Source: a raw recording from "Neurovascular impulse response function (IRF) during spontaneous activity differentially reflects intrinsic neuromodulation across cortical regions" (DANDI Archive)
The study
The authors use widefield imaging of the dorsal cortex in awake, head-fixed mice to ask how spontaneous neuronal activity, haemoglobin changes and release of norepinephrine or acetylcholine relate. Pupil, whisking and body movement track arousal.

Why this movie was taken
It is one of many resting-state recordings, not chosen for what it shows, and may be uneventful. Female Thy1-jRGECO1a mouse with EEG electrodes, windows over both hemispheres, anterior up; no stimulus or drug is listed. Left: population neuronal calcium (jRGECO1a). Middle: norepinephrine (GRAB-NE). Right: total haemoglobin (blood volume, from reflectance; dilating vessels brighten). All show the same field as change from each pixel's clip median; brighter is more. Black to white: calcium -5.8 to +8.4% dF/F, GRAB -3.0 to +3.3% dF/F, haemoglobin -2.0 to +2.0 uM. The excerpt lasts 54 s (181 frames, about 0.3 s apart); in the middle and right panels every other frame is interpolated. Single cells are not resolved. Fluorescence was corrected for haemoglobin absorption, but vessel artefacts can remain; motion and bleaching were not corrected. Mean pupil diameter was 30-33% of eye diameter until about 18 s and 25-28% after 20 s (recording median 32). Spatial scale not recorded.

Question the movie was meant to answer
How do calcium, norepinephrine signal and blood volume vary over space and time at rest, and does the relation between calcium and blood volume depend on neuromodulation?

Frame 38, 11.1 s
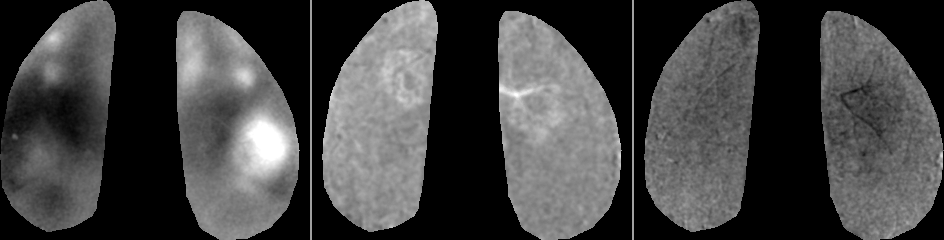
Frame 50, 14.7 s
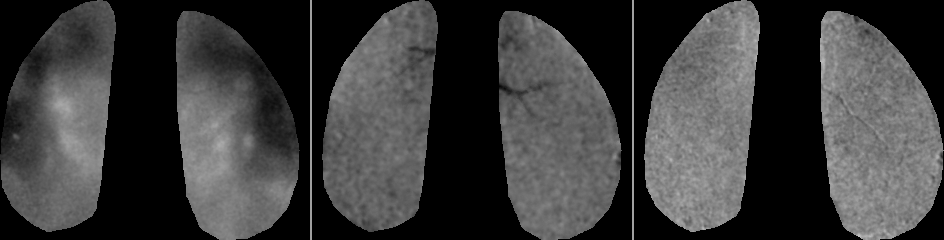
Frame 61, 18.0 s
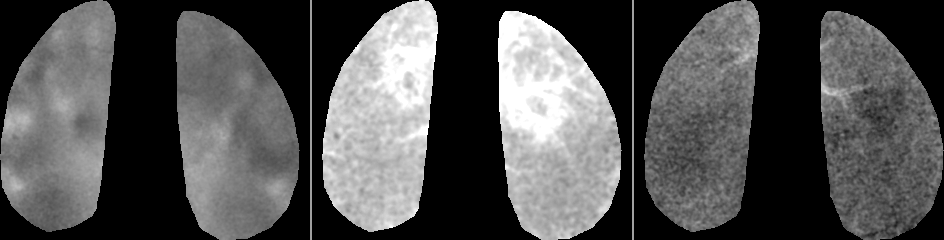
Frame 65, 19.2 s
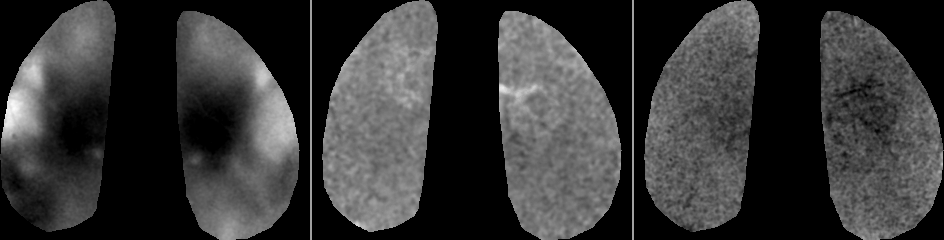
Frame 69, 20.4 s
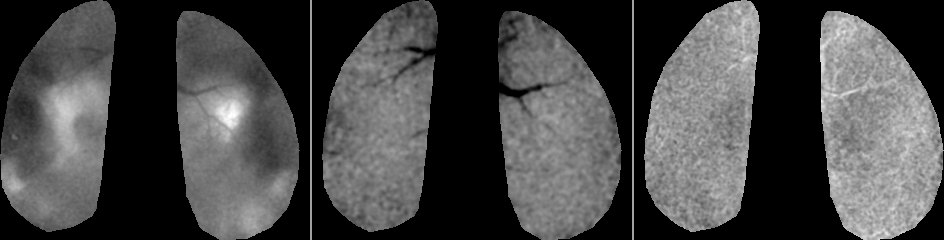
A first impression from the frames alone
Fixed GRAB-NE lobes change sign independently of the vessel trunk they surround. The same lobed or ring-like patches are brighter than their surroundings at 10.8-12.3, 18.0-18.3 and 54.0 s and darker at 32.4, 35.4-36.9, 43.2 and 47.7 s. The right trunk beside them does not share their sign: trunk dark with lobes bright at 12.3 and 25.2 s, trunk bright with lobes dark at 24.6 and 47.7 s, both bright at 18.3 s, both dark at 36.3 s. So at least two components are mixed here, and the trunk artefact cannot explain the lobes. A fixed expression gain on a real or false global signal could make the lobes, but at 47.7 s only the right lobes are dark, while right central blood volume is high and the left has fallen. That suggests local blood absorption, or a truly local change in the sensor signal, on top of the fixed gain. Which one is not decided.

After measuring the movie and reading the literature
Blood-linked patches in a mouse-brain norepinephrine-sensor signal
In five recordings from four awake mice, fixed patches or rings of cortex show exaggerated swings of a norepinephrine sensor that mirror local blood volume within the same 0.6-second sample, which most likely means blood was incompletely corrected for there, although a real norepinephrine effect has not been excluded.

What could not be tested comes first. Uncorrected and mean fluorescence, separate oxy- and deoxyhaemoglobin, histology and image registration are missing, so the cause below is inferred.

The lobes are real in the pixels. Middle-panel even frames are interpolated and frame 61 is partly saturated, so I used the other measured samples. A ring in left medial frontal cortex and patches around the right trunk brighten and darken more than the cortex beside them, in a pattern that repeats between halves of the clip (r = 0.80). The trunk behaves separately: it is dark while the lobes are bright at 12.0 and 25.2 s, and its sign agrees with the right lobes in 58% of samples. At 47.4 s both sides are dark; only at 48.0 s is the right alone.

The reader left open whether the second component is blood absorption or a local sensor change. The data lean towards blood. Here a fixed gain of about 1.5-1.65 explains part of the contrast, and adding local blood volume raises R2 from 0.65 to 0.83 on the left and 0.53 to 0.85 on the right, above all 74 time-shifted controls. In 5 of 5 active-sensor recordings from 4 mice, gain plus blood predicts unseen halves with R2 0.82-0.95. In 10 of 10 fits, more blood means less sensor light, strongest at zero lag. Masks moved elsewhere in cortex matched this dependence in at most 1.2% of placements, and crude vessel and motion regressors did not remove it. Constriction caused by norepinephrine should follow the sensor; here blood comes first if anything, though delays below 0.6 s are unresolved.

The mutant control cuts both ways. It shows small local blood residues of both signs, so these do not require norepinephrine. Yet it has no reproducible ring (0 of 1), as a real norepinephrine effect or a different expression pattern would also predict. I therefore put the blood-residue account at about 0.65.

Spatially uneven blood effects on green sensors are published (PMC12119086), and a similar system corrects with simulated path lengths (PMC11177117). Left as new is the ring or patch pattern remaining in corrected GRAB-NE maps; the source paper could not be read. The origin is unknown, and in one mouse the radii differ between two recordings. For users of these maps, zero-lag negative coupling inside such patches should be checked against uncorrected data before it is read as vasoconstriction.

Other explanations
(a) One fixed gain on global GRAB alone: a real part, not sufficient. Held-out R2 0.62-0.70 here and -1.55 to 0.57 in the other four, against 0.82-0.95 with Hb. About 0.05 as sole cause.
(b) Truly local norepinephrine release or sensitivity with vessel constriction: correct sign, fits absence in the mutant, and one recording (16137894) stays at about -0.2 with Hb 1.2-1.8 s later. Against: zero-lag peak with Hb first if anything in 10 of 10 fits, positive values at those later lags in three recordings, and small blood residues in the mutant. A sub-0.6 s or shared-drive relation is not excluded. About 0.2.
(c) Trunk or motion artefact: trunk and right lobes agree in sign in 58% of samples; the effect lies outside vessel masks and survives vessel/motion regressors. These are crude proxies. About 0.03.
(d) Pial vessels overlying the lobes: fine spatial correlation of GRAB with Hb at 36.6 s is 0.18 R and -0.15 L, where darkening by vessels should be clearly negative. About 0.02.
(e) Focus, glass or a gap: no matching ring seen in Hb or calcium noise maps, but these maps are vessel-dominated, and the change of radius between recordings fits a change of focus. About 0.05; it could also be the reason for uneven correction.

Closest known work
Nearest opened: PMC12119086 (passages). GFP signals from blood occlusion are comparable to GRAB signals, explain a large fraction of GRAB responses, and vary over cortical area and depth. Same: spatially uneven blood-driven green signal. Left as new: ring or patch shape, and residue in a haemoglobin-corrected GRAB-NE map, in 4 mice.
PMC11177117 (passages): a very similar two-fluorophore, two-reflectance system (GRAB-ACh) whose correction contains a path length taken from simulations; virus given into neonatal transverse sinuses. No rings in the passages read. That the present authors used this pipeline is inference.
PMC7647397 (passages): simulation; widefield light comes from many depths and is altered by surface vessels. Supports depth as a possible cause only.
PMC11265795 (abstract only): aberrant calcium waves after viral indicator expression; different effect.
PMC11134306 (abstract only): NE heterogeneity at cellular scale in prefrontal cortex; much finer scale.

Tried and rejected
Could the display make it? Interpolation and saturation were removed by using measured, unsaturated samples. Clip-median subtraction sets which moments look bright or dark but cannot create a fixed patch with its own Hb slope. Sampling every 6th frame without averaging can alias heartbeat and breathing, so the fast gain component could come partly from that. Depth averaging in widefield imaging could itself produce the blood residue. Each clip is 54 s of about 600 s, so constancy over the recording is untested.
Measurements against or inconclusive: no ring in the mutant; different radii between recordings; broad negative Hb coefficient in left anterior cortex; Hb alone predicts well in 16137850 (held-out R2 0.81-0.84); calcium contrast correlates with Hb at up to 0.41 in 16137894 and -0.35 in 16137850, and its coefficient is +0.15 to +0.34 in the main movie; vessel/motion regressors lowered held-out R2 here from 0.82-0.83 to 0.76-0.77; one placebo R2 test reached only p = 0.026. A check lags included saturated samples; a check repeats them without. Mutant masks do not overlap between halves (0.12).
A third right-anterior mask was empty and stopped a script; rerun with two. Pixel-noise maps did not show whether patches are brighter or dimmer.

